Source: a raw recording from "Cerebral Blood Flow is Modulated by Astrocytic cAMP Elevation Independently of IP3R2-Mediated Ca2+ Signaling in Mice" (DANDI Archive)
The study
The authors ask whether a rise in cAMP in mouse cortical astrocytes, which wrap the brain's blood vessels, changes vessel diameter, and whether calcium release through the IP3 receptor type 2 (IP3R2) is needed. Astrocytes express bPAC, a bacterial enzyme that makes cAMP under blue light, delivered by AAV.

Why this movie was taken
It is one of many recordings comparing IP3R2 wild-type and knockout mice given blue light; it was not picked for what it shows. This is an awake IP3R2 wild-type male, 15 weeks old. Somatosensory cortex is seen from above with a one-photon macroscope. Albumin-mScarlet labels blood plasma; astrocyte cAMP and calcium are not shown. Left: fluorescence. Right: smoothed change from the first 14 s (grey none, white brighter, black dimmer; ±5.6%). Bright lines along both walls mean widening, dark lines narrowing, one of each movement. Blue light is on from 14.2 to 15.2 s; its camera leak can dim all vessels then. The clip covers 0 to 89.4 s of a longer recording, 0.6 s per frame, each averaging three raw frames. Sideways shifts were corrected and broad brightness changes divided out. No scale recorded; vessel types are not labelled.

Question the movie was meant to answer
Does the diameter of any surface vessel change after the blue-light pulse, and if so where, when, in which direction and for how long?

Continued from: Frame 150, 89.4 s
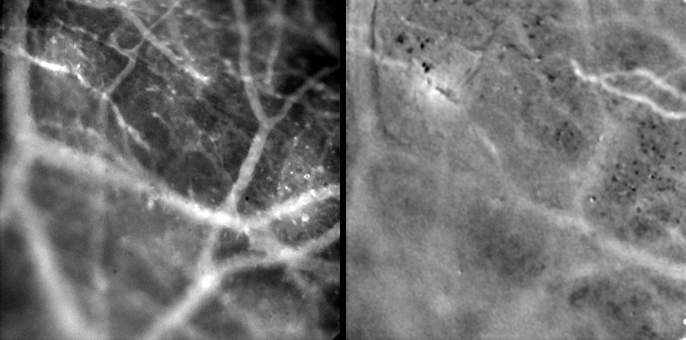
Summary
Smooth muscle sets arteriolar calibre under neuronal, endothelial, arousal and astrocyte influence, while veins change mostly passively. Plasma albumin outlines the vessels here; astrocyte cAMP itself is unseen. Two slender vessels, looped and Y-shaped, behave like arterioles, narrowing and widening together. They already swing before the light pulse, widening by about 5 to 10% at 4.2 s and narrowing at 6.6 and 9.0 s. Widening begins within the pulse and peaks at 15.6 s, 14 to 19% above rest, the largest dilation of the clip together with that at 72.0 to 72.6 s. It is over in about two seconds. Weaker dilations follow at 24.0 to 24.6 s, 31.8 to 35.4 s (with a dip at 33.0 s), 47.4 to 49.8 s, 55.8 s and 87.0 to 87.6 s. Between them the looped vessel narrows, most clearly near 41.4, 52.8, 58.8, 76.2 and 79.8 s, and it is still narrow at 89.4 s. The broad trunks, probably veins, often brighten as the arterioles narrow but never show clear matched walls. A movement-like texture accompanies or just precedes the dilations at 15.6, 24.6, 34.2 and 72.6 s, so movement and arousal explain much of the rhythm; the swings near 49 and 56 s lack it and look more like spontaneous vasomotion. cAMP may contribute.

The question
Yes, briefly. The looped and Y-shaped vessels, with the Y's twig, their continuations across the central trunk and the lower-junction branch, widen from about 15.0 s, peak at 15.6 s and are near or below rest by 17 to 18 s. Five other recordings from this study, two of them knockouts, also show arterioles widening within one to two seconds of the pulse, so this first dilation is probably triggered by the light or the animal's reaction to it, and seems not to require IP3R2. The cause is not shown: cAMP, arousal or movement, and direct photodilation, which occurs in mice without any light-sensitive protein (PMC5290324), all fit. Later widenings recur for a minute, mostly lasting one to four seconds, with no fixed relation to the pulse, and none is maintained. The broad trunks show no convincing diameter change. Aliased pulse or breathing adds uncertainty, and only a no-light or no-bPAC control could isolate cAMP.

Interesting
1. The looped vessel often regains tone before the Y's stem and overshoots into constriction (16.8 to 18.0, 25.8, 36.0, 58.8, 88.8 s). It also swings more in proportion to its width. It may have higher resting tone or different local drive. Moderately sure of the pattern, unsure of the cause. Faster diameter tracking with local neuronal recording and smooth muscle calcium imaging would test it.

2. Wavy lines crossing the Y's arms brighten slowly from about 44 s to a high near 69 s, and dip around several dilations, notably from 69.6 s, two seconds before the 72 s peak. They may be dural vessels, most of which constrict during locomotion in other mice (PMC4181491), but depth drift is a serious alternative. Low confidence. Depth-resolved two-photon imaging with locomotion and pupil tracking would separate these.

3. A patch beside the looped vessel brightens from about 32 s, its centre peaks near 60 s and then falls to about a third by 89 s, while its half-width grows from roughly 10 to 16 pixels. A spreading halo with a fading centre suggests a brief escape of labelled albumin from the fine vessel that then disperses, rather than plasma pooling inside it; nearby edges do not blur, which argues against a focus change. Moderate to low confidence. A z-stack and a second plasma tracer of different size would test it.

